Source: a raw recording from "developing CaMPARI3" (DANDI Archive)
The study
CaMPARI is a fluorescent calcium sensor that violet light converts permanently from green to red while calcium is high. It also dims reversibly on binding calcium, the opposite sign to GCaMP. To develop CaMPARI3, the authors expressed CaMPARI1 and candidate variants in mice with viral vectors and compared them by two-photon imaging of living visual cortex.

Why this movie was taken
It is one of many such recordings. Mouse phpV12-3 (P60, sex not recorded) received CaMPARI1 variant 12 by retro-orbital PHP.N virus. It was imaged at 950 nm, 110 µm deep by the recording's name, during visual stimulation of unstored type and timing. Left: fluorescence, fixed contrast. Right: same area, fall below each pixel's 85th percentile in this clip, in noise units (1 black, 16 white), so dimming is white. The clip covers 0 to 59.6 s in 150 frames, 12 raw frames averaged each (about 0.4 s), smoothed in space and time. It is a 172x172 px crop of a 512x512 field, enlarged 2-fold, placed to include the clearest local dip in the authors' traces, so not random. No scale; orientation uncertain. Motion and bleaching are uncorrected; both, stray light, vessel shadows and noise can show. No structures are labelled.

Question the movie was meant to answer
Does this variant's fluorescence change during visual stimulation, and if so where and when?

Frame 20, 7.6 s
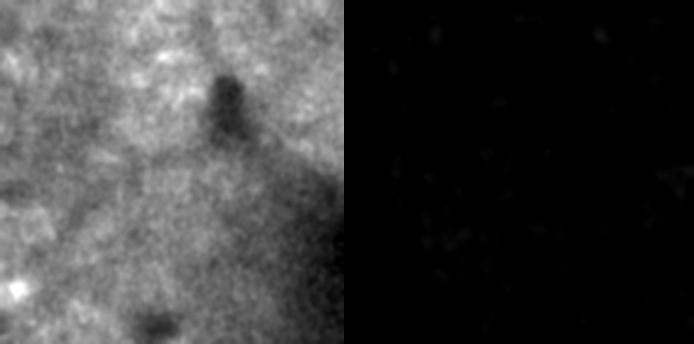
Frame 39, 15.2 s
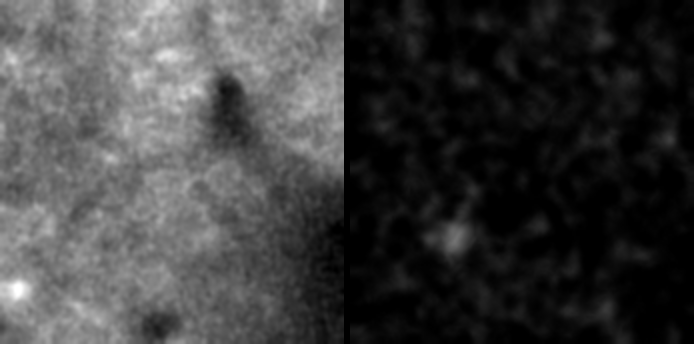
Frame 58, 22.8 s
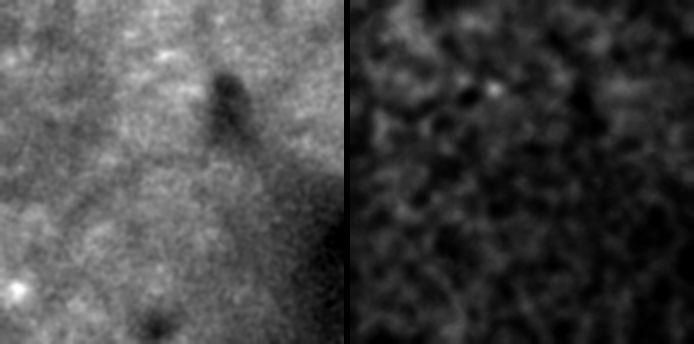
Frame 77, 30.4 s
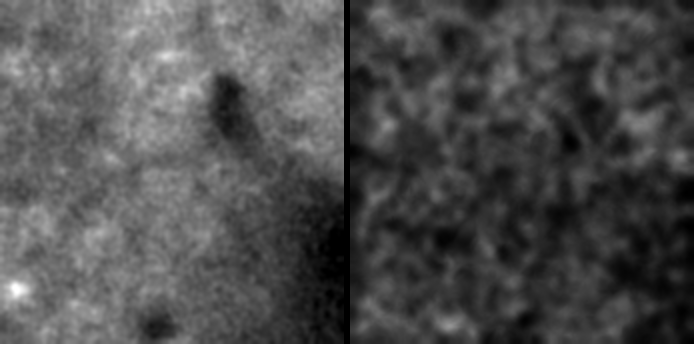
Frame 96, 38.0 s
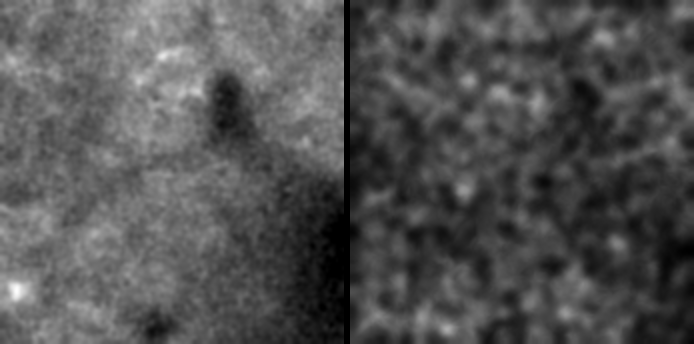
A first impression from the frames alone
One site responds repeatedly, with unequal dips that sit near an 8 s grid and two strong dips 32 s apart. Seen (from the notes' measurements): dips start at about 4.8, 12.4, 44.4 and 53.6 s. They are weak (5%), strong (11%), strong (10%) and weaker (7%). The two strong ones last about 4 s each and recover. The site shows no clear dip near 20, 28 or 36 s, and only a doubtful 4% dip near 39.6 s. Known: orientation-selective V1 neurons often respond to both opposite directions of one grating. Inference: if eight directions were shown at 8 s per trial, 12.4 and 44.4 s would be opposite directions of one preferred orientation, with the weak dips as neighbouring directions. The last onset is more than 1 s late for the grid, and four events are few.

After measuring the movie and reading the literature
A visual-cortex neuron probably following a stimulus clock
One nerve cell in mouse visual cortex dimmed its calcium sensor several times in a minute, roughly on an 8-second rhythm with two strong dips about 32 seconds apart, which fits but does not prove a preference for one stripe orientation in a standard moving-stripe test.

Three tests that the interpretation needs cannot be run: stimulus times, direction order and repetition at 64 s. The opposite-direction claim is therefore untested, and what follows is about 1 cell.

The cell is real. The patch overlies a ring-shaped profile, and 4 of 5 dips map to the same place; the 39 s dip is diffuse and doubtful. Movement stays within 0.2 pixel. Lows reach 7, 14, 5.5, 11 and 8 per cent below baseline and recover. Five of 7 slots show a dip beyond 150 control discs; those at 20 and 28 s do not. Processing could not have made these dips: the left panel is fluorescence on one fixed contrast, and a local fall then recovery is not bleaching. Smoothing and 12-frame averaging blur onsets by a few tenths of a second. The excerpt was chosen to contain a clear dip, so dip size and frequency are biased upward. Its 60 s length allows only one look at a 32 s lag.

The rhythm is moderately supported. Three of 5 onsets lie within 0.5 s of an 8 s grid, two are 1-2 s late. Clustering is p = 0.042 if 8 s is assumed but 0.18 if the period is free, so this cell alone does not prove 8 s. Help comes from elsewhere: a faint field-wide rhythm in this movie, with a possible vascular share, and 1 of 5 other movies with a similar one. In another mouse, rec_15978826, the top site repeats at exactly 32.0 s (r = 0.96; controls at most 0.75) with onsets near phase 5.3 s. That site and the present one were chosen for strong dips. Against this, the other 4 movies lack the pairing at their top sites, 3 lack the field rhythm, only 15 of 23 onsets in other movies fall in the predicted half-cycle (p = 0.105, though Rayleigh p = 0.04), and some dips in rec_15978826 begin in supposed gray time.

Print supplies a likely clock. PMC9871923 used 8 directions, 4 s grating, 4 or 8 s gray, 5 repeats at 950 nm and 30 Hz; with 4 s gray that is 9600 frames, and this recording has 9640. That it applies here is inferred.

I put a stimulus-driven 8 s trial clock at 0.8 and opposite directions at 0.6. A four-stimulus 32 s cycle would look the same, the 52 s dip has no partner at 20 s, and slot permutation is weak (p = 0.04 or 0.14). PMC9871923 already reports tuned and oriented CaMPARI1 dips of this size. All that is left as new is the variant and the delivery route.

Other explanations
1. A 32 s cycle (four stimuli repeated), so 12.4 and 44.4 s are the same stimulus. For: r = 0.96 at 32.0 s in rec_15978826. Against: related papers use 8 directions. The clip cannot separate this. About 0.15.
2. Random direction order and chance 32 s spacing. For: absent in 4 of 5 other movies; order not stated in passages read. Against: rec_15978826. About 0.1.
3. Spontaneous activity under light anaesthesia. For: period-free p = 0.18, two late brief dips, single long dips in other movies that run into gray time. Against: cross-movie phase and 32 s repeat. About 0.15 for the main dips, about 0.5 for the brief ones at 39 and 54 s.
4. Movement, focus, bleaching or display artefact. Against: shifts at most 0.2 px, cell-shaped dip maps, 150 control discs without it, recovery. Below 0.02.
5. Blood-volume change as the source of the faint field rhythm. Not excluded: it scales with brightness and the oval vessel's dark area changed about 0.6% at 8 s. It cannot make the cell-shaped dips.
Explanations 1-3 are alternatives to different parts, so their numbers need not add to one.

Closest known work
Nearest: PMC9871923 (opened). Same: CaMPARI1 family in mouse V1, 950 nm, 30 Hz, 512x512, dips to gratings, median response -0.105, 8 directions for 4 s with 4 or 8 s gray, 5 repeats. Differs: local AAV delivery, original CaMPARI1, population statistics. Left as new: only that variant 12 after systemic delivery shows such dips in one cell.
PMC6202339 (opened at passages): CaMPARI2 in V1, 8 directions, 4 s grating and 8 s blank; different sensor and trial length.
PMC10570384 (opened at passages): same gratings, 4 s gray with jGCaMP7s and 8 s gray with CaMPARI2; PHP.N vector in Cre lines.
PMC7092962 (not opened; opening only): depth dependence of mouse V1 grating responses.

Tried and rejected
Motion as cause: rejected. Bleaching: field fall 18%, slow, not local. Surround signal as cause: rejected, since the annulus dips at 20 and 28 s but the ratio does not. Onset clustering in this cell alone as proof of 8 s: rejected, period-free p = 0.18. Field 8 s rhythm as general: rejected, absent in 3 of 5 others. 32 s repeat as general: rejected, absent in 4 of 5 others; a second site in rec_15978826 peaks at 40.4 s (r = 0.83; 0.60 at 32 s). Slot permutation: too weak for opposite directions. Vessel area at 8 s: inconclusive.

